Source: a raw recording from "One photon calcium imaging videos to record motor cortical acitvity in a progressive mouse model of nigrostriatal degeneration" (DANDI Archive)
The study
The authors image excitatory neurons of the primary motor cortex (M1) in freely moving mice during a reach-to-grasp task, repeatedly at several ages. They compare controls with MitoPark mice, which gradually lose nigrostriatal dopamine neurons.

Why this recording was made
It is one of many in the collection and was not chosen for what it shows, so it may be uneventful. It is control (non-parkinsonian) mouse ncb1828 at the 18-week age point, cells listed as layer 5 corticospinal neurons. Virally delivered CaMKII-GCaMP6f brightens as calcium rises when a neuron fires. M1 is seen from the side through a prism GRIN lens with a head-mounted one-photon microscope. Left: fluorescence, with out-of-focus glow; blood vessels look dark. Right: same field, local change from baseline (dF/F minus its 25 px blur, zeroed at each pixel's 25th percentile; black -0.5%, white +5.7%); active neurons appear as bright spots, but vessel edges can also show with motion or width changes. Filmed at 20 Hz; 7 raw frames averaged per frame (0.35 s); 171 frames, 0-59.45 s, an excerpt of a longer session. Reach times and scale are not given; no motion or bleaching correction; orientation may be rotated or mirrored. Field-wide changes are removed on the right.

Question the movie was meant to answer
Where and when are M1 neurons active during the session, for comparison across ages and with MitoPark mice?

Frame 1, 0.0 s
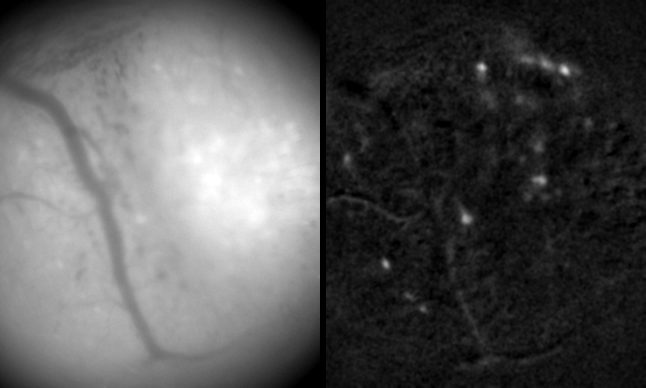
These are excitatory neurons of the mouse primary motor cortex, listed as layer 5 corticospinal cells, whose axons normally carry motor commands to the spinal cord. They integrate synaptic input on basal and apical dendrites. When they fire, voltage-gated channels admit calcium, which binds GCaMP6f and brightens the cell; the signal takes roughly a second or less to fade after a short burst, so each flash reports recent spiking rather than single spikes. In the intact brain, nigrostriatal dopamine shapes this output through the basal ganglia and thalamus; this control animal supplies the reference against which dopamine loss is judged.

At the start, activity is sparse: about ten compact sites stand above their own baselines while most of the tissue stays quiet. One cell beside the large vessel has a rounded body tapering into a short process, probably the base of its apical dendrite. Near the field's edge, several active spots lie in a row, either neighbouring somata or parts of a dendrite. The broad raw glow beyond the vessel mostly reflects indicator expression and out-of-focus fluorescence, so it does not itself show firing. The thin lines tracing vessels probably reflect slight tissue movement or changes in vessel width. Whether the mouse is reaching is unknown.

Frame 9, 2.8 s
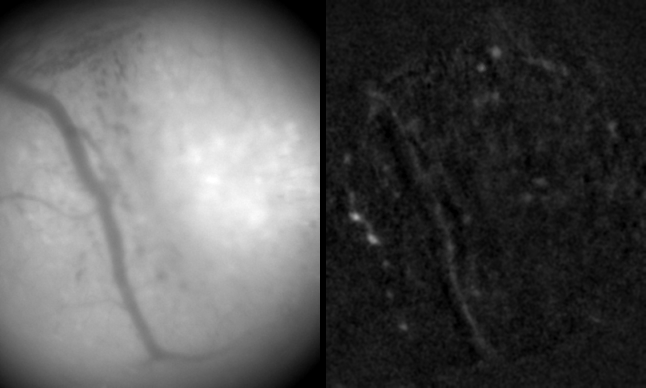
The population falls almost silent, then a different small set of neurons fires. The cells active at the start dim together over about two seconds, including the one beside the large vessel and the row near the field's edge, until at 2.1–2.4 s hardly any site stands out. That decline is slower than GCaMP6f usually decays after a short burst, so their firing probably tapered off rather than stopping at once, although strong indicator expression can also buffer calcium and slow its clearance.

Other cells take brief turns within this decline. By 1.4 s a neuron across the vessel lights up with a tapering process, while a small cluster in the strongly expressing region strengthens; both then fade. Two sites across the vessel end the lull: they begin to rise together at 2.4 s and are bright by 2.8 s. They lie two to three cell widths apart, so they are probably separate neurons driven by a common input, though parts of one cell remain possible. The tapers point roughly the same way, supporting aligned apical dendrites. The vessel outline appearing at the same time suggests slight brain movement or a width change, but these compact sites lie off its edge.

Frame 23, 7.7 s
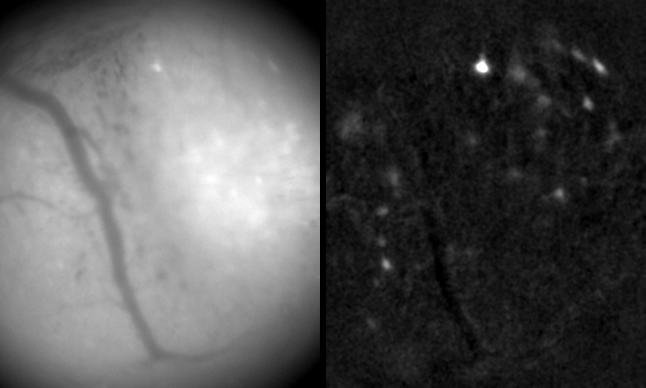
One neuron near the field's edge becomes by far the most active cell. It flickers at 3.8–4.5 s, sags, then from 5.6 s climbs without pause, and by 6.6 s it stands out in the raw fluorescence, where it is still brightening at 7.7 s. A climb over two seconds is too slow for a single burst, so repeated spiking is probably adding calcium faster than the cell clears it. A short process from its rounded body suggests the base of a dendrite. Farther along the same edge another site has a small transient at 3.5 s, then a larger one that peaks near 6.6 s and declines while still bright. It and its neighbours are stretched along the rim of the field, as off-axis GRIN-lens aberration would do to a round cell (astigmatism, PMC12048154), so their shape is poor evidence for a dendrite.

Across the large vessel, the earlier pair fades by 4.5 s, rises together again at 5.2 s, then fades. This repeated co-activation fits shared input to neighbouring cells, or two parts of one cell. A third site begins slightly before them at 4.9 s and outlasts them at 5.9 s, so it is a separate cell. The vessel's darker core could reflect widening or a focus shift, not neural silencing.

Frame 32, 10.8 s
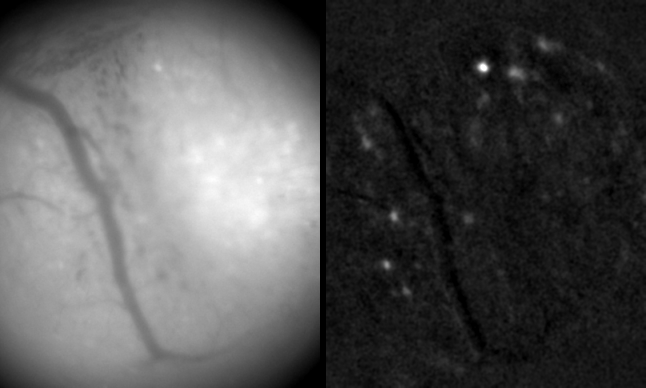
A second neuron joins the strongly active cell near the field's edge, making them the most active pair. It emerges as a diffuse glow by 7.3–7.7 s and is intense by 8.4 s, fast enough for a high-frequency burst. It stays strong through 9.1 s, then fades over a second or more, suggesting continued spiking before firing tapers. The first neuron reaches its own maximum in raw fluorescence at 8.4–8.8 s, just as this neighbour peaks, which fits drive shared by the two. A cell across the vessel climbs over the same second, to a peak near 8.8–9.1 s, so the shared input may be task- or movement-related, though one coincidence cannot show this.

Activity then passes on: a nearby edge group peaks around 9.8 s as the stretched sites farther along weaken. By 10.8 s most cells have dimmed, while the first neuron, active for about five seconds, has lost only some 40% of its peak, so it is probably still spiking at a falling rate.

The vessel darkens along one side between 10.5 and 10.8 s while its other side brightens; this is abrupt for dilation and more likely reflects tissue movement.

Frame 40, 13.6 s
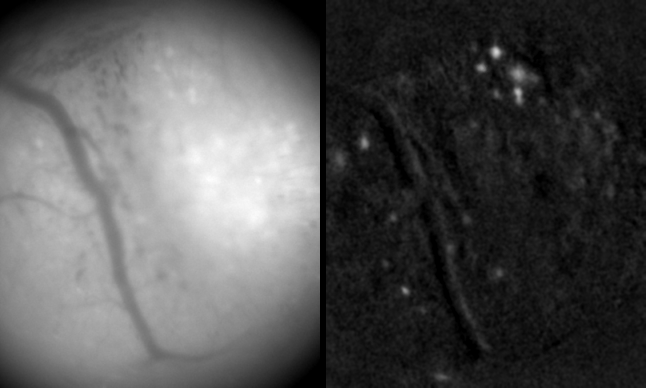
Two neurons on opposite sides of the large vessel fire together, then activity passes to others. The cell across the vessel is already stirring at 10.1–10.5 s, then climbs from 11.2 s in step with an elongated site in the edge group; both peak near 11.9 s, bright enough to show in raw fluorescence, and fade in parallel until 13.3 s. The matched rise suggests simultaneous bursts, probably from shared input; the decline over more than a second fits spiking that tapers as calcium is cleared. The first cell's thin process, clearest early on, is probably an apical dendrite. The elongated site has two lobes that rise and fall together at first, but at 13.6 s only the lobe nearer the edge rises again, which favours two adjacent neurons over a soma with its dendrite.

The long-active edge neuron continues its slow decline, while a neighbour goes from undetectable at 12.9 s to bright at 13.6 s, consistent with a fresh burst.

The vessel signal vanishes by 13.3 s, then returns with its dark and bright borders on opposite sides from before, which supports tissue displacement over dilation.

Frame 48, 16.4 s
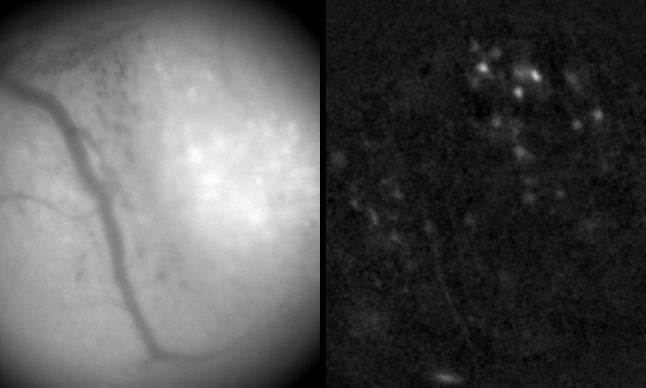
Neighbouring neurons near the field's edge are recruited almost together but then follow different courses, so this cluster shares a period of activity without firing in lockstep. Three of them rise between 13.3 and 14.0 s. The cell brightest at 13.6 s peaks at 14.0 s, holds with a second bump at 14.7 s, then fades over about two seconds. The outer lobe of the site that burst earlier with the cell across the vessel fires again, strong from 14.0 to 15.4 s, while the inner lobe stays at a low level and fades; the short taper it shows is therefore probably a touching neighbour. The cell beside it fires in two steps, a first burst near 14.3 s and a larger one at 15.4 s. Another, the long-active neuron, weakens until 15.7 s, then brightens again by 16.4 s. A near-common onset followed by separate bursts could reflect common drive combined with different inputs or excitability in each cell; it does not show that one cell excites the next.

By 16.4 s weaker signals appear in scattered cells on both sides of the large vessel, suggesting broader recruitment. The paired vessel borders are gone by 14.7 s, so large tissue displacement is unlikely to explain the later changes.

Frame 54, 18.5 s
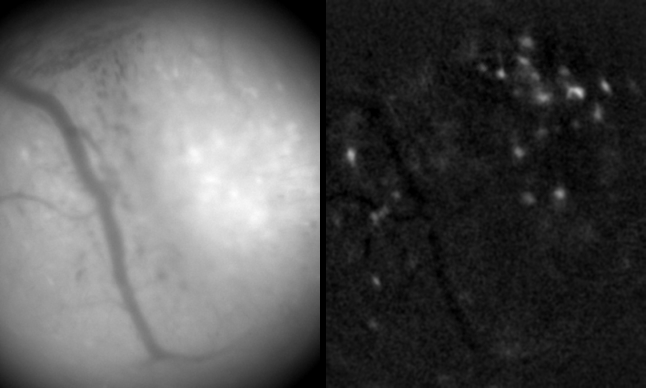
Activity moves along the field's edge and recruits cells farther inside the strongly expressing region. The edge neurons brightest at 16.4 s fade to about half over a second, while a group farther along takes over. One neuron there peaks at 17.8 s, and a hooked site climbs steadily from 16.8 s and is intense by 18.2–18.5 s; its shape could be two touching somata or a soma with a dendrite.

Several well-separated neurons jump in the same frame, at 17.5 s: one in the edge group, two farther in and one across the vessel. This near-simultaneous recruitment suggests a brief common input. One of the inner cells, already glowing weakly, doubles its signal and shows a long, thin process pointing toward the field's edge. This is probably its apical dendrite, carrying calcium from back-propagating spikes or dendritic input. The cell then dims gradually, while another neuron beyond it peaks slightly later, at 18.2 s.

Across the vessel, a further cell brightens sharply at 18.5 s. The vessel and its side branch darken intermittently, from movement, focus or width changes, including at 17.5 s, but these compact neurons do not follow that pattern.

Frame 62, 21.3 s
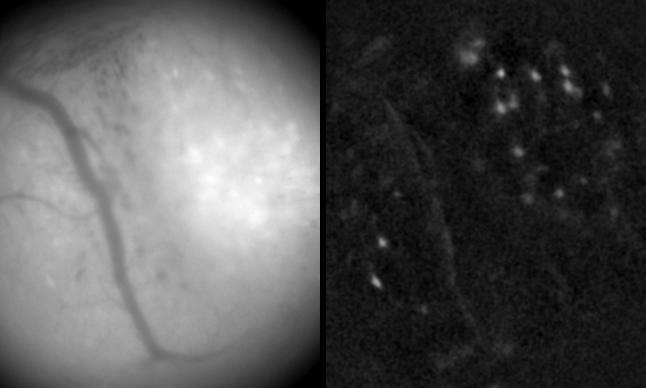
Firing spreads to the largest number of neurons seen so far, then contracts. One neuron in the edge cluster fires hard for about two seconds: it appears at 18.5 s, peaks at 19.2–19.6 s, when it shows in raw fluorescence, then declines to half by 21.3 s, consistent with sustained spiking that tapers. Its thin process, probably the apical dendrite, drops from view by 21.0 s while the soma is still bright. Thin dendrites can clear calcium faster, but a weaker signal would also be lost in the background first.

Around it, neighbours along the edge and cells farther in light up, and near 20.0 s about sixteen sites on both sides of the large vessel are active at once. Their peaks are spread over about a second, one inner cell at 19.6 s and others at 19.9–20.3 s, so the population probably shares drive that each cell follows with its own timing. By 21.3 s most have faded, while two adjoining sites just inside the strongly active cell flare, probably fresh bursts.

Across the vessel, a cell with branching processes is active at 19.9–20.3 s, then two others by 21.0 s. The vessel changes from dark to bright, again suggesting movement or width change, but these compact cells do not follow its outline.

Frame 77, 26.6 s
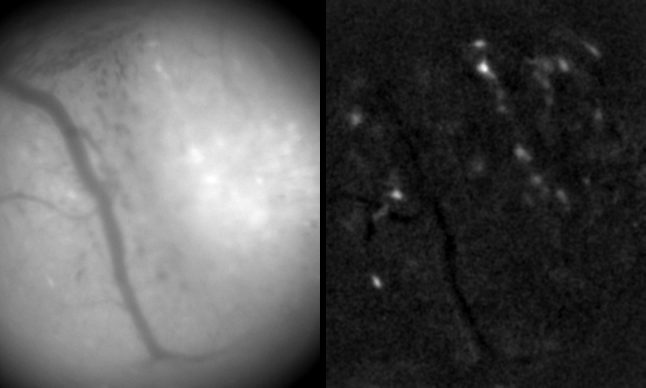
Firing in the edge cluster passes through three neurons in turn. The first flares at 21.7 s, is the brightest cell in the field at 22.0 s and fades over about two seconds. The next, at the outer side of the cluster, becomes compact and bright by 23.1 s and is intense at 23.8–24.8 s, when it also stands out in the raw fluorescence, then declines; a cell farther along the edge peaks with it at 24.1 s. As these fade, the cell just inside rises at 25.9 s and is the brightest in the field by 26.6 s. The longer plateau suggests sustained spiking, the other rises fresh bursts. A faint beaded trail runs inward from the last cell. It could be a dendrite filling with calcium, but it overlaps sites active earlier, so aligned neighbouring cells are equally possible.

Neurons farther in, lying in a row, are active together at 23.8–24.8 s, weaken, and one brightens again by 26.6 s. Across the vessel, one cell fires at 22.4 s and more strongly at 25.5 s, while a soma-like site and branched process light up at 22.8–23.1 s, nearly fade, and return at 26.6 s. The vessel and side branch darken at this return, which could distort the process's outline, but the soma-like site was equally bright in the first episode without so dark a vessel, supporting real activity.

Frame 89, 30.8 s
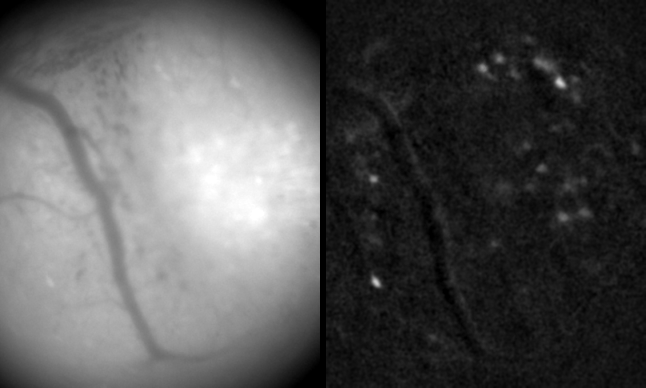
Firing in the edge cluster spreads along the edge, then settles in a neuron farther along. The cell that took over at 26.6 s stays intense through 28.0 s and fades over nearly three seconds, slow enough to suggest continued, tapering spiking. Around its peak, a row of neighbours along the edge lights up, most clearly at 28.0 s, consistent with shared drive. Another neuron is indistinct at 28.7 s but bright by 29.4 s and becomes the brightest edge cell by 30.8 s.

The inner site on the beaded trail flares separately at 27.3 s and fades before the bright soma, favouring a neighbouring cell over its dendrite. Deeper neurons keep taking turns, including a curved group at 28.7 s.

Across the vessel, the soma-like site dims at 27.3 s while the branched site stays active, so they may be different cells. A third neuron there weakens, then fires again from 28.7 s. The vessel's later dark core and bright border probably reflect movement or width change.

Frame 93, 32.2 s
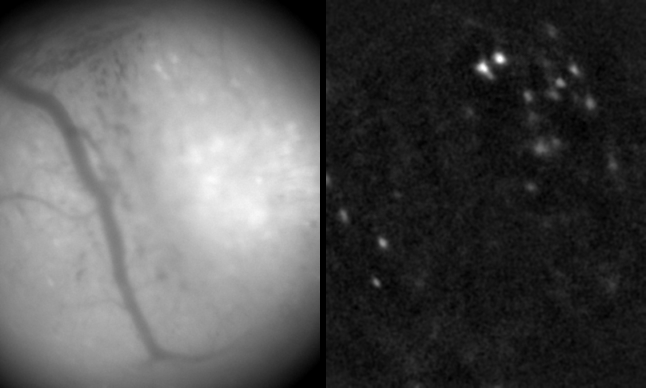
Two adjacent neurons in the edge cluster burst in close succession. Both are only weakly active at 31.1 s. The rounder one jumps by 31.5 s, while its tapering neighbour rises at 31.8 s and matches it by 32.2 s, when both stand out in the raw fluorescence. The fraction-of-a-second lag fits shared drive reaching cells with different inputs or thresholds, but does not show that one excites the other. The second cell lies where the long-active neuron fired at 6–12 s. Its taper now points inward, yet that side stayed dark when the same spot was at its brightest then, so the taper is more likely an overlapping second neuron than the base of this cell's dendrite.

The previously dominant edge neuron peaks at 31.1 s and fades over about a second as several neighbours along and just inside the edge switch on. Farther in, one cell peaks at 31.5 s and dims, while a blurrier pair, probably away from the focal plane, strengthens by 32.2 s.

Across the vessel, the brightest cell tapers off as a nearby one climbs. The vessel outline largely vanishes by 31.1 s, before these bursts, so tissue movement is unlikely to explain them.

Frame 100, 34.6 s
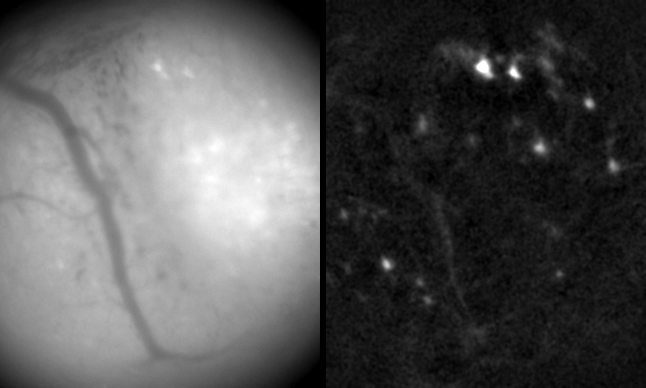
One edge neuron keeps firing while its former partner falls silent and a different neighbour joins. The tapering cell stays intense throughout, well beyond a single GCaMP6f transient. In raw fluorescence it surges to a peak near 33.2 s, sags slightly by 34.0 s and surges again at 34.6 s, so it is probably firing repeated bursts. The rounder cell that burst just before it fades to half over about a second, which argues that they share some drive but not a common firing duration. On that side, a cell with its own short taper appears at 33.2–33.6 s and then doubles by 34.6 s, bright enough to stand out in the raw fluorescence. Its second step coincides with the tapering cell's second surge, again suggesting shared input.

Farther along the edge, one neuron peaks near 33.6 s and slowly declines as the next brightens. The inner pair also separates: one cell strengthens and sharpens through 34.3 s while the other disappears, so they are probably distinct neurons, and the stronger need not be out of focus.

Across the vessel, earlier cells fade and another fires by 34.6 s. The vessel outline returns, so the diffuse streak beside the tapering neuron could be dendrite or tissue movement.

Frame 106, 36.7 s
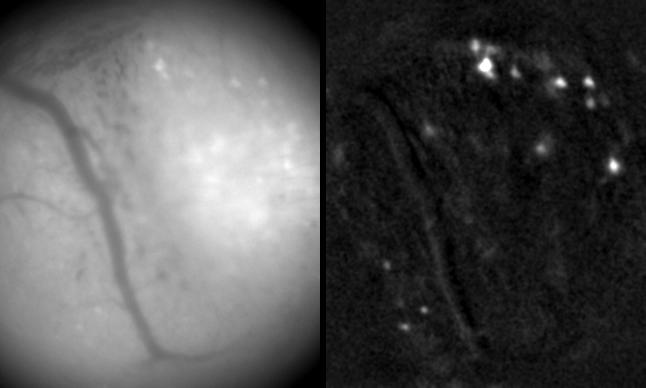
Firing spreads along the field's edge while one neuron sustains its output. The tapering cell, active since 31.8 s, crests in raw fluorescence at 35.0 s and has lost only about 30% by 36.7 s, so calcium is probably still being replenished by spiking at a falling rate. Its newest tapered neighbour fades gradually over about two seconds, as expected if spiking wanes.

Farther along, one neuron appears at 35.3 s and is bright by 36.0 s, while the next peaks at 35.7 s and declines. A close neighbour of it then rises from 36.0 s and overtakes it by 36.7 s; the opposite time courses show two neurons. Another dims until 35.7 s, then re-brightens strongly, probably a new burst, and a small site beside the tapering cell also climbs. Overlapping but staggered activity again suggests partly shared drive.

The inner neuron bright at 34.3 s fades over about a second and then recovers partly by 36.4 s. Across the vessel, the brightest cell fades and two small sites are active by 36.7 s. Paired vessel borders from 35.3 s suggest tissue displacement, but they persist while the inner neuron recovers and while neighbouring edge cells change in opposite directions, so displacement cannot easily explain either.

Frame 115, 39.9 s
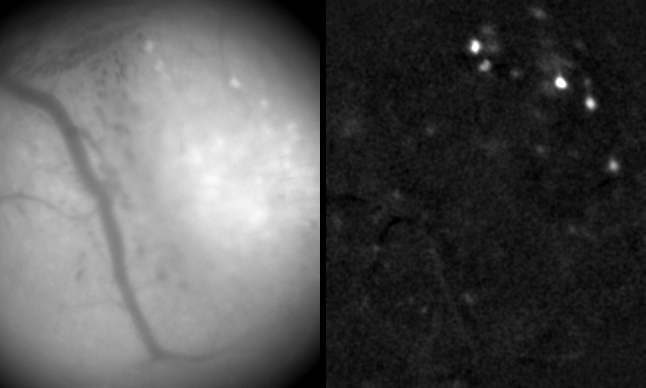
The tapering edge neuron finally winds down after more than five seconds of strong activity, and firing passes to others in the cluster. It holds its level through 37.1 s, then fades over about two seconds, as expected if spiking tapers while calcium is cleared. The small site beside it becomes intense by 37.8 s and stays so, indicating a separate neuron with its own spiking. Farther along, a moderately active cell strengthens by 38.5 s and remains bright, now obvious in the raw fluorescence.

The next two sites exchange dominance: one fades by 38.5 s, then its dim neighbour rises sharply at 38.8–39.2 s. A thin, curved process lights up with this burst, running through the faded site, then weakens while the soma stays bright. It is probably a dendrite filling with calcium, though the faded cell may contribute.

Deeper neurons and those across the vessel largely fall quiet, so activity becomes concentrated in a few edge cells. The paired vessel borders fade by 38.5 s, making displacement an unlikely cause of the later burst.

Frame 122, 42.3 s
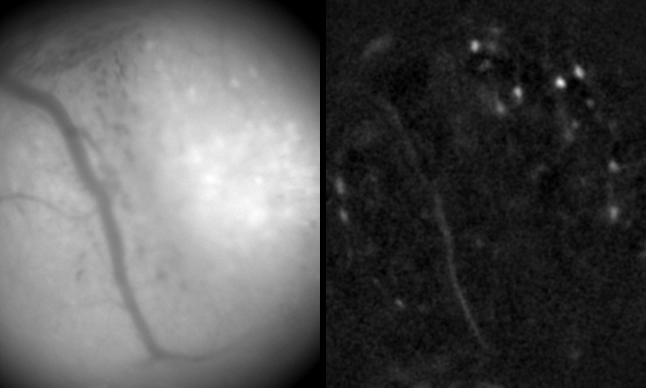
Firing shifts from a few sustained edge neurons to a broader set with brief turns. The two brightest edge cells hold through 40.6 s, then decline gradually over the next two seconds without going silent, consistent with slowing spike rates. A third fades faster as a touching site lights up at 40.2–40.6 s and then dims, probably a separate neighbour.

Just inside the edge, one neuron is faint at 40.6 s, bright by 41.3 s and fading by 42.0 s; a deeper cell takes an even shorter turn at 41.6 s. By 42.3 s a fresh edge neuron, an adjoining pair within the cluster and another cell farther along have all risen, and two sites far across the large vessel brighten almost together. This near-coincident recruitment suggests renewed common input, possibly movement-related.

A thin streak passing the dominant soma at 42.0 s could be dendrite, but the vessel brightens too, from movement, focus or narrowing, so the streak is uncertain. The compact cells' different time courses support real firing.

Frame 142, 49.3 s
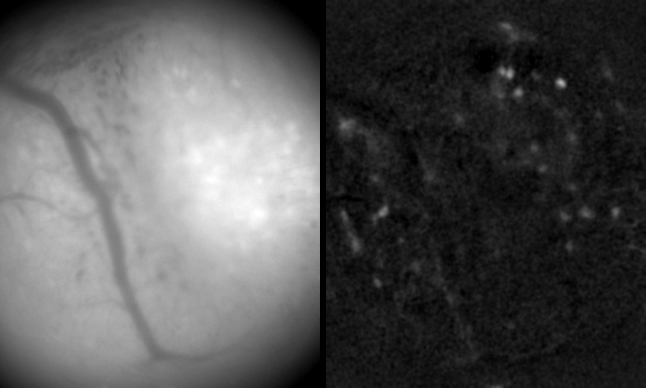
Activity sweeps through one part of the edge cluster, then returns to neurons that fired earlier. From 43.4 s a patch just inside the edge brightens, peaking near 44.1 s as two sharp sites, one elongated, within a diffuse glow that is probably out-of-focus cells and dendrites. A cell far across the vessel peaks in the same frame and one at the opposite margin is bright too, which fits a common input. The vessel's two edges both brighten, so narrowing or a focus change may add to the glow.

As the patch fades, an edge neuron that had dimmed by 44.8 s becomes the brightest by 45.8 s and is still active at 49.3 s, consistent with renewed, repeated spiking. Its neighbours join by 46.9 s, including one from the earlier patch, then decline unevenly, while a site at the extreme edge lights up by 48.6 s.

Three neurons lie in a row farther inside the field. Two switch on together near 45.2 s and again at 48.6–49.0 s; the third was only fading from a burst that peaked at 44.4 s the first time, but rejoins at 49.0 s. The repeat fits shared input to the pair most clearly, though the vessel shifts at 49.0 s.

Across the vessel, the far pair fades by 46.9 s and cells near the side branch take over by 48.3 s. The streak there at 49.3 s may be movement, since the branch darkens too.

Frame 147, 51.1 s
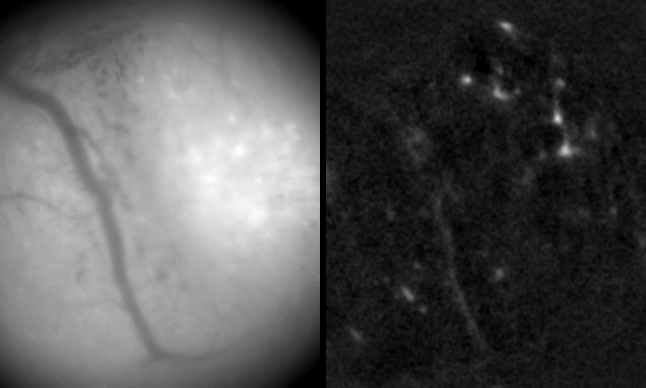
The population passes through a brief lull and then recruits a largely different set of neurons. The edge cells and the row of three inner neurons active at 49.3 s fade together, leaving hardly any site strongly active near 50.0 s. From 50.0–50.4 s several separate sites then rise within about a second: a cell on the cluster's vessel-facing side, a hooked site beside it and two neurons farther in; a site at the extreme edge that had been fading re-brightens from 50.7 s. This near-synchronous onset suggests a new wave of common input, possibly movement-related.

The two inner neurons become the brightest by 51.1 s, visible even in raw fluorescence, so they are probably spiking repeatedly. One tapers into a thin process that runs toward the edge and past the fading neuron there, probably its apical dendrite. A small neighbour of these cells peaks at 50.4 s and dims as they climb, so it is a distinct neuron.

Across the vessel, a pair lights up at 50.4–50.7 s. The vessel's bright line strengthens only from 50.7 s, after the first onsets, so movement or narrowing cannot easily explain them.

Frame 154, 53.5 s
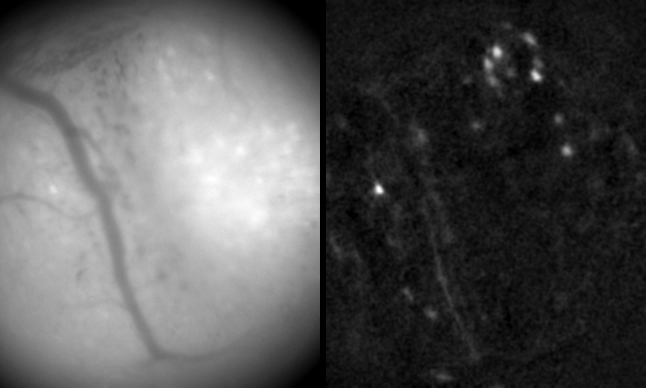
A new group of neurons bursts almost together as the previous wave runs down. The two inner neurons still strengthen to peaks at 51.4 and 51.8 s, then dim gradually, consistent with slowing spike rates. The thin process between them and toward the edge is gone by 52.5 s while both somata still glow. This fits faster calcium clearance in a thin dendrite, or a weak signal dropping below background.

In the edge cluster, two neurons are prominent by 52.1–52.5 s. One fades by 53.2 s, while the other holds and is bright again at 53.5 s. Several neighbours around them then switch on at 53.2–53.5 s. Some lie at the rim of a patch that had been darker than its usual baseline, the place of the long-active neuron of the earlier minutes' firing; the darkness most simply reflects that cell's silence against a baseline its own activity had raised, not inhibition of the newcomers.

Across the vessel, a neuron near the side branch goes from undetectable at 52.8 s to the brightest in the field by 53.5 s, probably a high-frequency burst. Its coincidence with the edge group suggests shared, possibly movement-related, input. The vessel's changing lines may reflect movement or width changes, but cannot readily explain this compact cell's flash.

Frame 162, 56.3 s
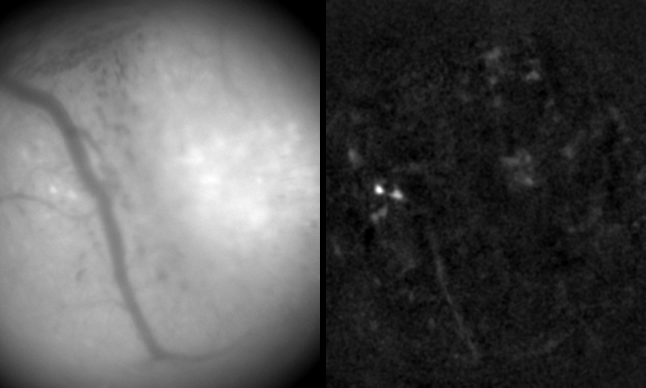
Activity shifts from the edge cluster to neurons across the large vessel. The edge group stays strong through 54.6 s, then dims together and is faint by 56.0 s, one cell more slowly than the rest, consistent with a shared drop in drive and calcium clearance. The neuron near the side branch instead strengthens after its initial burst, peaks around 54.6 s and remains bright at 56.3 s, so it is probably spiking repeatedly rather than showing one long transient. A thin line running from its soma at 54.6 s may be its dendrite, but it is too faint to be sure.

As this cell declines, an adjoining site appears at 56.0 s and brightens sharply by 56.3 s, when another site lights up just beyond. Their later onsets favour separate neurons joining in, though dendrites of the first cell remain possible.

At the far margin, an elongated site flares from 53.9 s, peaks near 54.6 s and fades by 56.0 s, in step with a cell on the cluster's vessel-facing side. Its whole length changes together, so it could be a dendrite, but it is stretched along the rim of the field, where GRIN-lens astigmatism distorts round cells (PMC12048154). It outlasts the vessel's brief brightening at 53.9 s, which argues against movement alone.

